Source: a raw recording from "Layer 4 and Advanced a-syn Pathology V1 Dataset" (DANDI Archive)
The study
Alpha-synuclein preformed fibrils, which seed Lewy-like aggregates, were injected into mouse primary visual cortex (V1). Neuronal calcium was then imaged there in living mice, in layer 4 at 3-6 months and in another mouse line at a later stage.

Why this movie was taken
It is one of many runs, spontaneous or with visual stimulation, collected to follow V1 activity after injection; it was not chosen for what it shows. It is a spontaneous run of Scnn1a-Cre:GCaMP8s mouse 1085, 3 months after injection; the file does not say whether fibrils or control. Two-photon imaging shows GCaMP8s, a calcium indicator mainly in layer 4 excitatory neurons, brighter when they fire; aggregates are not labelled. Left: fluorescence, fixed contrast. Right: same field, dF/F above each pixel's 30th percentile in this clip, 0% (black) to +151% (white); speckle is noise, embossed edges are motion. 150 frames, 0.4 s apart (0-59.6 s), each averaging 4 raw 10 Hz frames (377-976 of 3000), so fast events are blurred. Rigidly aligned and smoothed; bleaching not corrected. Scale not recorded; orientation may be rotated or mirrored.

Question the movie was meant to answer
Without a recorded visual stimulus, which cells change in calcium signal, when, how often, and are any changes shared between cells?

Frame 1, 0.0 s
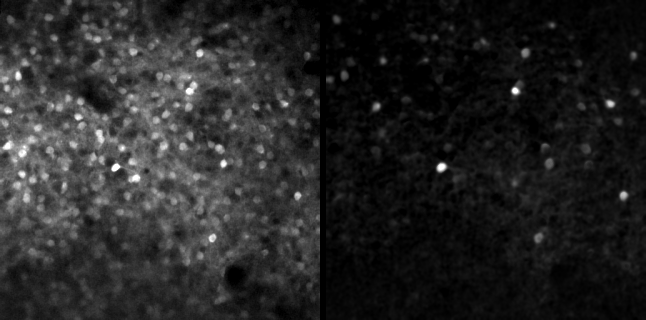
The layer 4 excitatory neurons of this mouse's visual cortex are sparsely active: of the hundred or more GCaMP8s-labelled cell bodies, only a dozen or so stand clearly above their own baseline. One central neuron is near or above the top of the dF/F range, with a faint process beside it that may be its dendrite, and a few cells toward the other side of the field are also strongly raised. These cells are scattered among quiet neighbours, so no local patch is active as a block. Because the clip starts mid-recording, their calcium could be rising or already decaying from earlier spikes.

In V1 generally, layer 4 receives thalamic visual input and passes it on through dense recurrent connections; without a stimulus, ongoing thalamic and cortical input and behavioural state still drive spikes. Spikes open voltage-gated calcium channels, and calcium binding brightens GCaMP8s. The diffuse glow between somata is neuropil, mostly labelled dendrites and axons, while the round dark gaps are probably blood vessels.

Bright resting fluorescence alone is not activity, since expression differs between cells. The run asks which neurons fire, how often and whether together; with treatment unknown and aggregates unlabelled, it cannot by itself show an alpha-synuclein effect.

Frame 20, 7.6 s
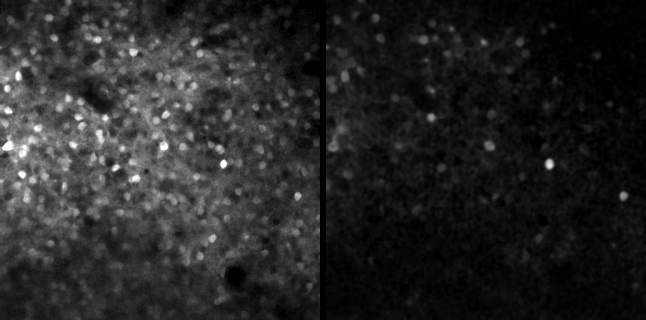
The active set of layer 4 neurons turns over within seconds, each cell on its own time course. The central neuron stays near or above the top of the range until 0.8 s, then falls in steps to about a third of baseline above rest by 7.6 s, so its burst was ending as the clip began. Meanwhile, two neurons on the round vessel's side step up together by 0.8 s: the inner stays high, while the outer, already raised at the start, loses about half its signal by 7.6 s. A cell bordering the oval vessel climbs until 2.4 s, then stays partly elevated. GCaMP8s fluorescence halves in about 0.2 s in mouse brain once firing stops (PMC10060165), so these long signals probably reflect continued or burst firing.

There is also a weak shared component. Neuropil brightens across much of the field at 0.8 s and again from about 2.0 to 3.2 s, then is back at its clip baseline by 4.4 s as most cells fade. At 7.6 s, neuropil and several somata near the strongly labelled edge rise together, with another cell toward the centre. This is probably common input or a state change, but one local rise is not proof of synchrony.

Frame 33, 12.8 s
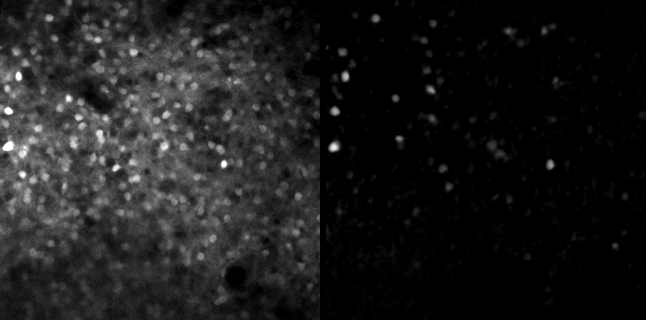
The rise near the strongly labelled edge develops into a sustained local episode. Two neurons there step up together at 8.0 s and are near or above the top of the dF/F range by 8.4 s. A third, between them, starts about one frame later and climbs more slowly, reaching a comparable level by 9.6 s. All three remain active at 12.8 s, though weaker. Surrounding neuropil is raised with them for about three seconds, well above neuropil elsewhere, and falls only by 11.2 s, before the somata do. That fits local input lasting seconds, or the labelled cells' own dendrites and axons, with firing that outlasts it.

Elsewhere timing is more individual. The central neuron that was brightest at 0.0 s fires again more weakly at 8.4-9.2 s. Of the two persistent neurons on the round vessel's side, the outer fades towards baseline, while the inner dips at 8.4 s, recovers by 9.2 s and stays high to 10.8 s before declining. The cell bordering the oval vessel goes quiet by 11.2 s and fires again at 12.0 s.

At 12.0 s neuropil brightens field-wide, then falls by 12.8 s: possibly shared input, but embossed edges implicate motion too.

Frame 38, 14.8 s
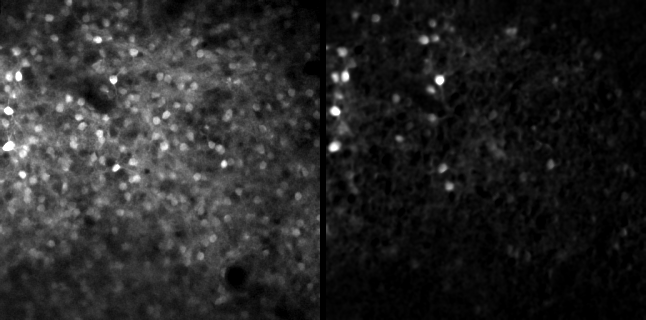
The episode near the strongly labelled edge is renewed rather than ending: its neurons, weaker at 12.8 s, are bright again by 14.8 s. A further cell beside one of them, only weakly raised earlier, strengthens sharply by 13.2 s and stays raised, so the strongly active group has grown.

A second focus develops at the oval vessel. A nearly silent neuron there climbs from 13.2 s to near or above the top of the range at 14.0 s and, after a dip, again at 14.8 s. The thin process running from its soma is probably a dendrite filled with calcium during burst firing. Its immediate neighbour was already active, holds a steady level from 13.2 to 14.0 s and loses ground as the first cell peaks, so adjacent cells are not locked together. Another neuron flares only around 14.0 s.

At 14.8 s onsets do coincide: the oval-vessel neuron, a pair further beyond that vessel and two cells near the labelled edge all step up in one frame, while the inner cell on the round vessel's side stays low. Neuropil brightens around many dark somata in the same frame, suggesting shared input that only some cells convert into spikes. The dip at 14.4 s spans neuropil and several cells, so focus shifts may exaggerate the step.

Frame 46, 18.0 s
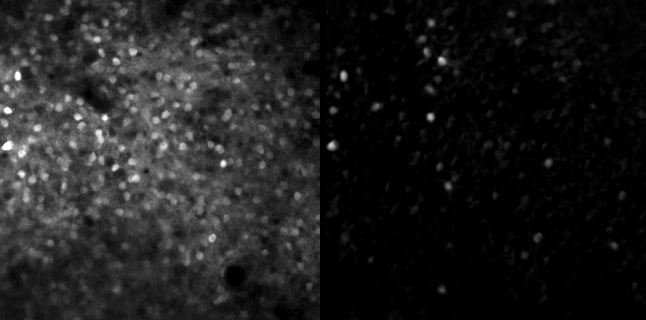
The layer 4 neurons at both foci mostly separate in time, so neither group behaves as a locked ensemble. Near the strongly labelled edge, most of the active cells decline from 15.2 s, but one stays near the top of the range through 16.8 s before weakening. At the oval vessel, the strongest neuron peaks at 14.8-15.2 s and falls to about half by 16.4 s, just as the cell at the vessel's other end rises; that cell is still raised at 18.0 s. This could be a handover through recurrent connections, but one sequence cannot show a link.

That rise also belongs to a broader event. At 16.0 s two widely separated cells, the pair beyond the oval vessel and the cell at the vessel's end step up in the same frame, and the two distant cells fade by 16.8 s. Neuropil brightens field-wide at 16.0-16.4 s, fitting shared input that recruits a handful of neurons. A neuron on the round vessel's side peaks later, around 16.8 s.

Two cells beyond the oval vessel brighten at 17.6-18.0 s, but motion makes these onsets and the general dimming at 18.0 s uncertain.

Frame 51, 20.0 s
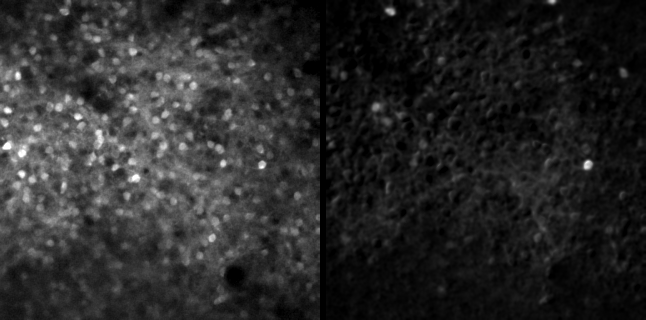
Layer 4 passes through a quiet spell, and then a few scattered neurons start firing. From 18.0 s, the active neurons near the strongly labelled edge, at the oval vessel and beyond it fade together, and by 19.2 s few stand clearly above baseline. The fading continues over several frames, making a real lull likelier than the dimming at 18.0 s alone allowed. Gradual decay over about a second suggests that these cells mostly stopped spiking and cleared their calcium.

At 20.0 s one neuron on the round vessel's side, silent at 19.6 s, jumps to near the top of the range, probably a burst. A cell at the field's border had begun rising by 19.6 s, and a cell between the labelled edge and the oval vessel flares again. In the same frame neuropil brightens across much of the field, especially toward the round vessel, while many somata remain dark. Broad input that makes few cells fire could do this, but embossed somata show that the tissue also shifts at that moment more than at most other times, so a change of focus is at least as likely a cause of the neuropil rise.

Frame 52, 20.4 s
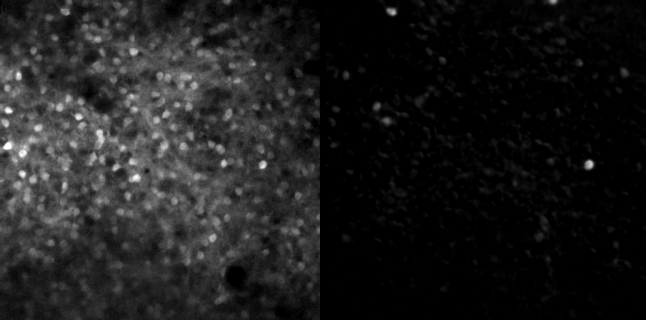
The broad brightening collapses within one frame, while the few strongly active layer 4 neurons keep most of their calcium signal. Neuropil falls to or below its clip baseline across nearly the whole field. The bursting neuron on the round vessel's side remains the strongest cell, only slightly weaker, and the cell at the field's border is still clearly raised. Between the labelled edge and the oval vessel, the flaring neuron loses about a third of its signal, while a neighbour that rose with it holds steady and now matches it.

This split makes the somatic events more convincing: calcium in these cells outlasts the background change, fitting recent burst firing with either slow clearance or some continued spikes.

The neuropil change is harder to read. A very brief shared input could fade this quickly with GCaMP8s, but the whole field also shifts back between frames, so movement or a focus change probably explains much of it.

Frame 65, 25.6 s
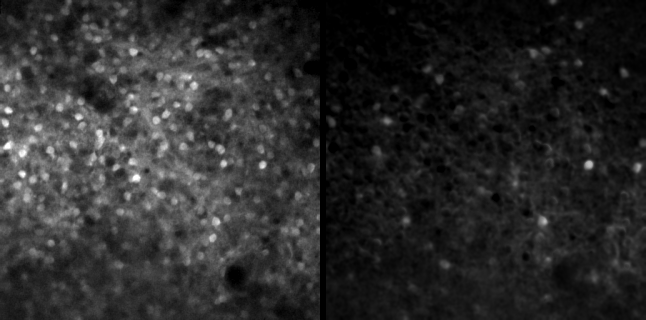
Layer 4 stays mostly quiet while one neuron on the round vessel's side keeps firing. Its calcium sags by 21.6 s, then strengthens again to reach or pass the top of the range by 22.8 s, and declines slowly until 25.2 s. Renewed firing explains this better than slow clearance, the alternative left open at 20.4 s. By contrast, the cell at the field's border fades to near baseline, as expected if its spiking stopped or became rare. Several scattered neurons rise modestly around 22.8-23.2 s without forming a strong shared event.

At 25.6 s, neuropil brightens across much of the field while many somata and the round vessel stay dark. Two separated neurons on that vessel's side jump together: one from near baseline, the other already faintly rising at 25.2 s. The persistent cell between them also rebounds, by more than the neuropil does, so at least three cells respond. As at 20.0 s, this could be broad input recruiting few cells; the repeat makes that somewhat more plausible, but embossed edges still leave movement or focus change as a contributor.

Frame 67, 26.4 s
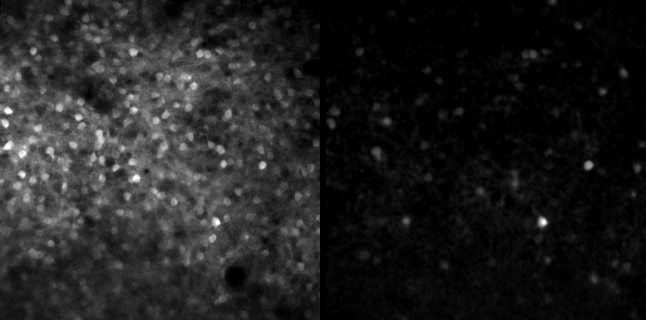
The two layer 4 neurons that jumped together at 25.6 s now part ways, so any input they shared did not produce matched firing. The one nearer the round vessel climbs to near or above the top of the dF/F range by 26.0 s and holds there at 26.4 s, while its partner near the field's border fades steadily. The rising cell probably kept spiking in a burst, and the faint process at its soma may be a calcium-filled dendrite. The partner probably fired only briefly. Between them, the persistent neuron keeps its renewed signal at 26.0 s, although neuropil is already falling, and then declines again by 26.4 s while still clearly raised.

Neuropil drops across most of the field by 26.0 s and further by 26.4 s, as the embossed edges disappear. The vessel-side neuron gains signal against this fall, so a field-wide brightness change cannot explain its rise. The rapid neuropil collapse resembles that at 20.4 s: a brief shared input remains possible, but movement or focus change probably contributed much of the broad brightening.

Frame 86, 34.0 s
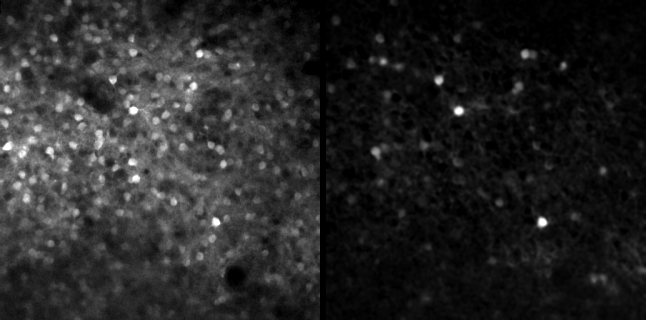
Three separated layer 4 neurons jump together at 28.0 s and then fire for seconds. A neuron beside the oval vessel, rising slightly from 27.6 s, and one of an adjacent pair farther from that vessel both leap to near the top of the dF/F range within one frame, and the neuron near the round vessel, already active, strengthens in the same frame. Neuropil barely changes, so neither motion nor a background flash explains the step, and a common input is likely. Recruitment then becomes staggered: a cell between the first two follows by 30.0-30.4 s. The older persistent cell finally falls near baseline by 30.4 s.

These cells, including the distant one near the round vessel, weaken until 32.8 s as neuropil darkens, the paired cell most. By 34.0 s both strong neurons recover, and a neighbour bordering the oval vessel flares from 33.2 s. Shared drive probably waxes and wanes over several seconds, though focus or motion may add to it. The selective rebound argues for real spiking: the pair and the intermediate cell barely recover, while a faint process, possibly a calcium-filled dendrite, appears beside the oval-vessel neuron.

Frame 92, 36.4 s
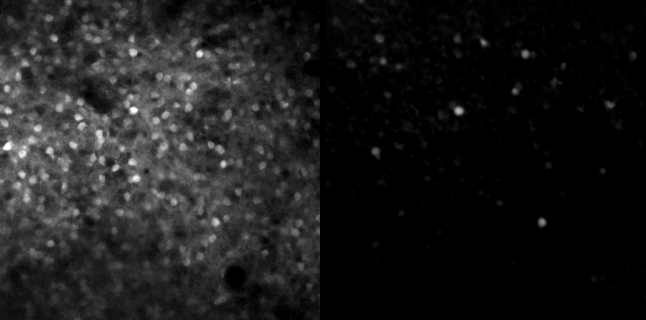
The layer 4 episode winds down in stages, with a brief broad event partway through. The cell bordering the oval vessel stops first: it is still bright at 34.8 s, clearly weaker at 35.2 s and faint by 36.0 s. The strong neuron beside it and the one near the round vessel stay high until about 35.2-35.6 s, then decline over several frames, probably as firing slowed and calcium cleared.

At 35.6 s neuropil brightens field-wide, but the earlier burst cells are not boosted. Instead, a few scattered cells rise, including one between the oval vessel and the nearest field border, one toward the opposite border and one above the round vessel. Thin processes, possibly dendrites or axons, also brighten near the first. With little embossing, this supports brief shared input better than the 20.0 s event did. By 36.0 s neuropil collapses; the first two cells stay partly raised while the third fades quickly. Because even resting tissue looks dimmer at 36.4 s, focus change may exaggerate the final decline.

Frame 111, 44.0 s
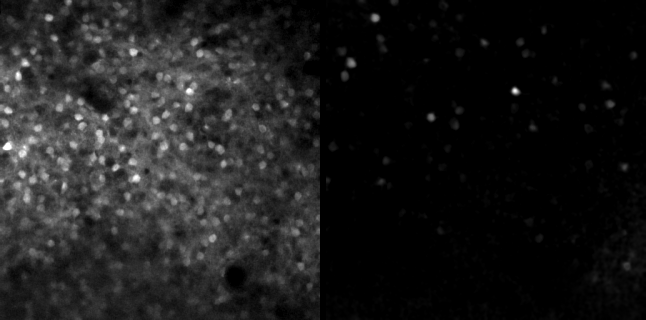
Layer 4 activity passes to a new set of neurons, and several of them start together. The two leading cells of the last episode finish first: both are raised at 37.6 s, weaker at 38.8 s and near baseline by 41.6 s, as expected if firing tapered off. Around 39.2-39.6 s the field is almost silent. A neuron near the field border beyond the oval vessel is modestly active at 38.8 s, dips by 39.6 s, then leaps to or past the top of the range at 41.2 s and slowly decays. In that same frame a distant neuron past the field's centre, a cell bordering the oval vessel and a weaker one near the labelled edge also step up, without a neuropil flash, which favours common input. A cell near the first stays raised, and its neighbour is also weakly active by 44.0 s.

Other timing is individual. A neuron across the midline from the oval vessel, one of the brightest at 0.0 s, is partly active at 37.6 s, falls silent by 38.8 s and fires again from about 42.0 s, more strongly from 43.2 to 44.0 s. So brief coincident onsets occur without one lasting synchronous ensemble.

At 40.0 s neuropil brightens broadly but few somata do. Shared subthreshold input is possible, but edge-like contrast implicates motion, as it does at 37.6 s.

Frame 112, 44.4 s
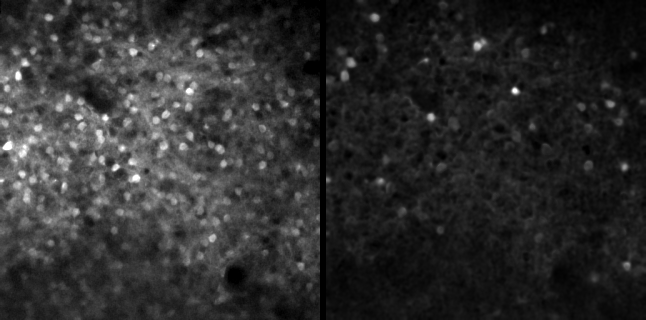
Layer 4 receives another brief, broad event, and only a few neurons turn it into strong calcium signals. Within one frame neuropil brightens by nearly a fifth across the whole field while many somata and both vessels stay dark, as at 35.6 s. Beyond the oval vessel, a neuron that was silent at 44.0 s jumps well above baseline, and its weakly active neighbour rises with it. Both probably fired a short burst. The already active cell bordering the vessel also strengthens, a thin process nearby, probably a dendrite or axon, lights up, and several scattered cells rise modestly, including some near the opposite border.

The neuron across the midline from that vessel stays near the top of the range. Of the pair near the field border beyond the vessel, one changes no more than its background and the other gains. A weakly active cell nearer the vessel fades into the brighter background, so the effect is not uniform.

Active somata barely shift sideways, which makes shared input more plausible, but a focus change could still add to the neuropil rise and the fading cell.

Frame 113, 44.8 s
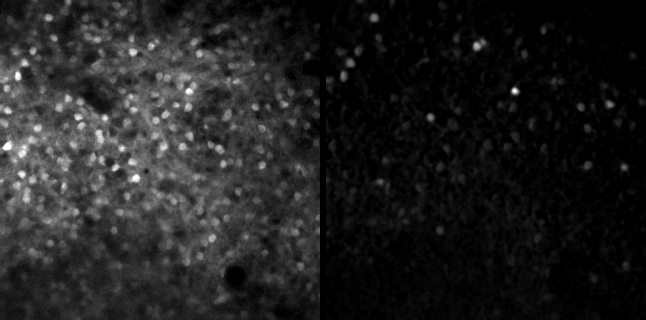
The broad layer 4 event ends within one frame, but the neurons it recruited keep much of their calcium. Neuropil falls close to or below its clip baseline almost everywhere and the thin process near the oval vessel nearly vanishes, while the two neurons that rose together at 44.4 s are only somewhat dimmer. The cell bordering the vessel weakens more, and the neuron across the midline from it stays fairly near the top of the range, so its firing probably continues or its calcium has barely begun to clear.

Many somata that were dark or level with bright neuropil at 44.4 s now stand faintly above it. Brief shared input could do this if it left small, slower-clearing calcium rises in many cell bodies. A focus change that dims neuropil and sharpens somata could produce the same reversal, so these faint cells are not secure evidence of spiking. The persistent bright cells are better evidence that some neurons fired.

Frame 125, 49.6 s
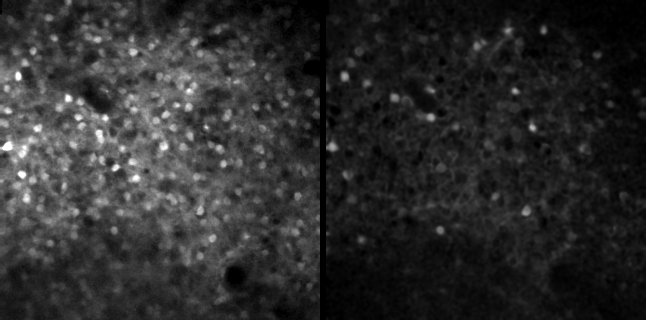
Layer 4 falls nearly silent and then starts a new episode led by two neurons along the strongly labelled edge, the same two that led the episode there at 8.0 s. At 45.6 s most recently active cells and the neuropil have dimmed, including the neuron that was brightest at 44.8 s, so its burst probably ended soon after. One edge neuron keeps a moderate signal, and the other starts rising by 46.4 s. Both then leap in the same frame at 46.8 s and reach or pass the top of the dF/F range by 47.2 s, as neuropil brightens, and a process, probably a dendrite, appears at the second soma. Starting together twice suggests that these two share an input or a connection. From 47.6 s both decline steadily over about two seconds while neuropil collapses, which points to firing that tapers off rather than background change.

Other cells keep their own timing. The formerly brightest neuron recovers at 47.6-48.0 s, while a more central one flares at 46.4 s and again at 48.8-49.2 s.

At 49.6 s broad neuropil brightening returns, with three spots bordering the oval vessel and two distant neurons raised. Tissue barely shifts, so this again fits selective recruitment by shared input, though focus change may contribute.

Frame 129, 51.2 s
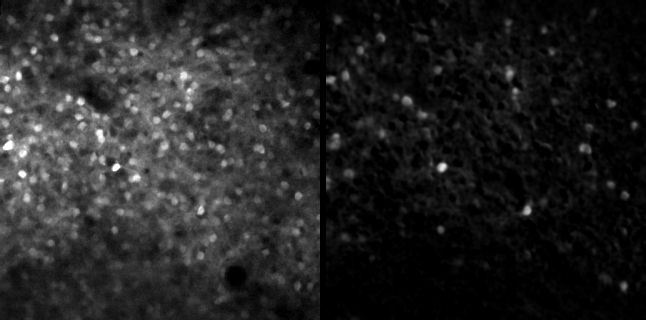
The central layer 4 neuron that was brightest at 0.0 s, barely raised at 49.6 s, now starts a second strong burst. It lies on the central side of the oval vessel, is modestly active at 50.0 s, rises to near the top of the dF/F range by 50.4 s and holds there through 51.2 s. A faint process beside it at 50.4 s may be its dendrite. Renewed spiking probably sustains it, because the broad neuropil rise, which this time lasts until about 50.8 s instead of one frame, is fading meanwhile. A more distant neuron toward the round vessel stays raised throughout, whereas two cells active at 49.6 s on the far side of the centre weaken by 50.4 s, so the broad event again leaves no shared time course.

Several scattered cells appear from 50.4-50.8 s. These are less secure: the oval vessel loses its sharp dark outline just then, suggesting that the focal plane shifted and exposed different tissue. The main burst began before the outline was least distinct, so it is more convincing.

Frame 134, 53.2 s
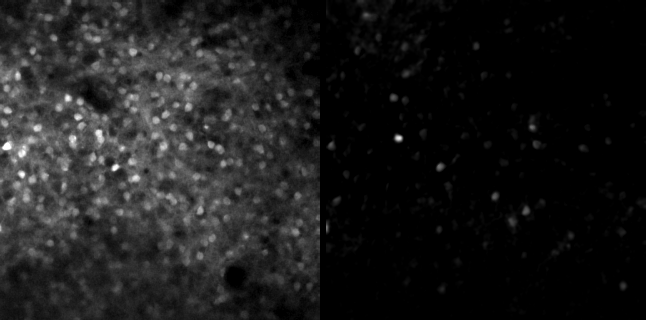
The layer 4 burst beside the oval vessel winds down as a different neuron fires. The burst cell holds near or above the top of the dF/F range through 51.6 s, then dims in steps to a moderate level by 53.2 s, probably because spiking slowed and calcium cleared. Between the vessel and the strongly labelled edge, a neuron only faintly raised at 52.4-52.8 s jumps by 53.2 s to become the most active cell in the field. Neuropil is near its clip baseline by then, so this is probably a cell-specific burst.

Two adjacent cells bordering the vessel trade places: one fades from 51.2 s while its neighbour gains and is stronger by 52.8 s, so proximity again does not give shared timing.

The vessel's dark outline returns by 52.0 s and several cells that appeared around 50.8 s then fade, strengthening the suspicion that a focus shift exposed them. That refocusing may also exaggerate the burst cell's first drop.

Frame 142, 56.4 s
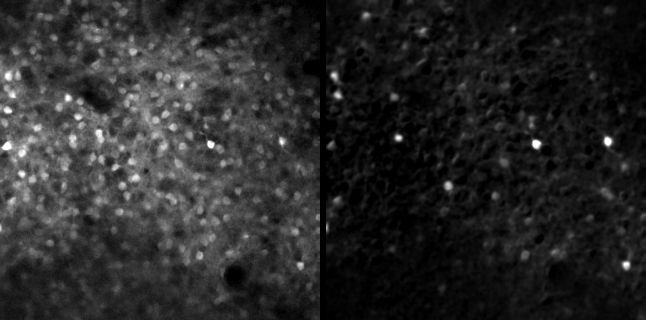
Layer 4 recruits neurons across much of the field over about two seconds, in small groups that start nearly together. The burst cell between the oval vessel and the strongly labelled edge stays strongly raised through 56.4 s, so it probably keeps spiking, while a neuron bordering that vessel climbs to a peak at 54.0 s and fades. At 54.8 s, a neuron toward the opposite border and two at the labelled edge begin rising, and all three are stronger at 55.2 s. A second step comes at 56.0 s: a cell nearer that border, only modestly raised before, jumps to the top of the dF/F range, and a cell beyond the round vessel, weak since 54.8 s, leaps in the same frame. Thin processes radiating from the first soma are probably calcium-filled dendrites.

These rises persist while neuropil brightens and dims, arguing for real firing. Two pulses of shared drive reaching different subsets would fit better than a smooth sequence, though independent bursts cannot be excluded. The neuropil flash at 53.6 s is mostly motion, but the milder rise at 56.0-56.4 s accompanies genuine bursts.

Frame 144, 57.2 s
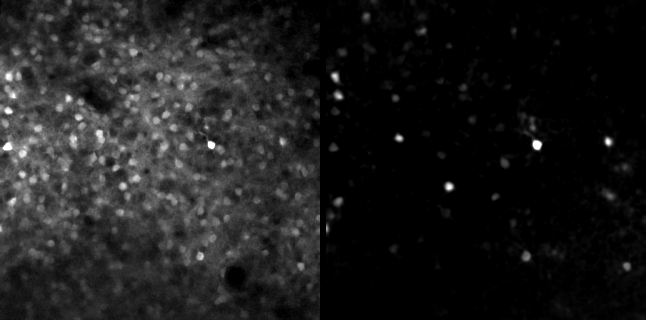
The staggered recruitment in layer 4 breaks up: some neurons keep bursting while others wind down. The neuron between the field's centre and the border opposite the labelled edge stays at or above the top of the dF/F range, and a branching thin process beside its soma stands out more clearly by 57.2 s. A thin link to the soma makes a calcium-filled dendrite likely, fitting sustained spiking, but the process crosses the site of the small central cell that flared at 46.4-49.2 s, which may add to it. A neuron near the centre is only moderately raised at 56.4 s, then strengthens by 56.8 s and holds, and one beside the round vessel gains modestly by 57.2 s.

By contrast, the cell nearer the border weakens and the one beyond the round vessel fades faster, probably because firing slowed and calcium began to clear. The older burst cell near the oval vessel and two edge neurons remain raised.

Neuropil falls over the same two steps to near or below its clip baseline, and embossing disappears, so brief input, motion or focus could explain that drop. None of these easily explains somata that rise as others fall, so cell-specific firing is likelier.

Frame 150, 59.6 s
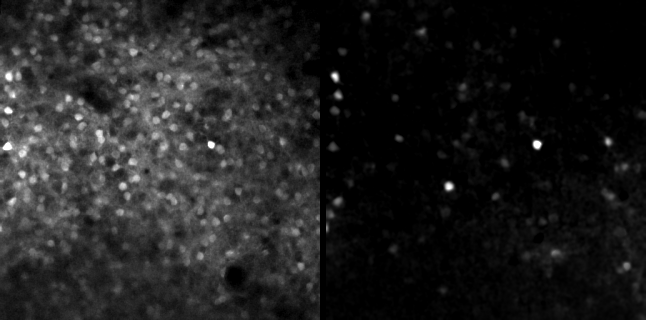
The layer 4 episode thins out without a common stop, leaving a few neurons active when the clip ends. The neuron between the field's centre and the border opposite the labelled edge and the more central one stay near or above the top of the dF/F range, so both probably keep spiking, although clipping could hide a slow decline. The first cell's branching process weakens from 58.0 s, nearest the soma first, and is mostly gone by 59.2 s while the soma stays bright. If it is a dendrite, its small volume may clear calcium faster, or its input may have weakened; part of it may belong to another cell.

The older burst cell between the oval vessel and the labelled edge dims in steps, with a small rebound at 58.4 s, and is weak by 59.6 s. The cell beside the round vessel declines sooner. Two edge neurons persist through neuropil changes, including a motion-marked rise at 58.0 s.

Over the minute, firing looks sparse. Cells stop at their own times, but small sets start in the same frame more often than chance would give, so some drive is probably shared. One clip cannot establish fixed ensembles or a fibril effect.

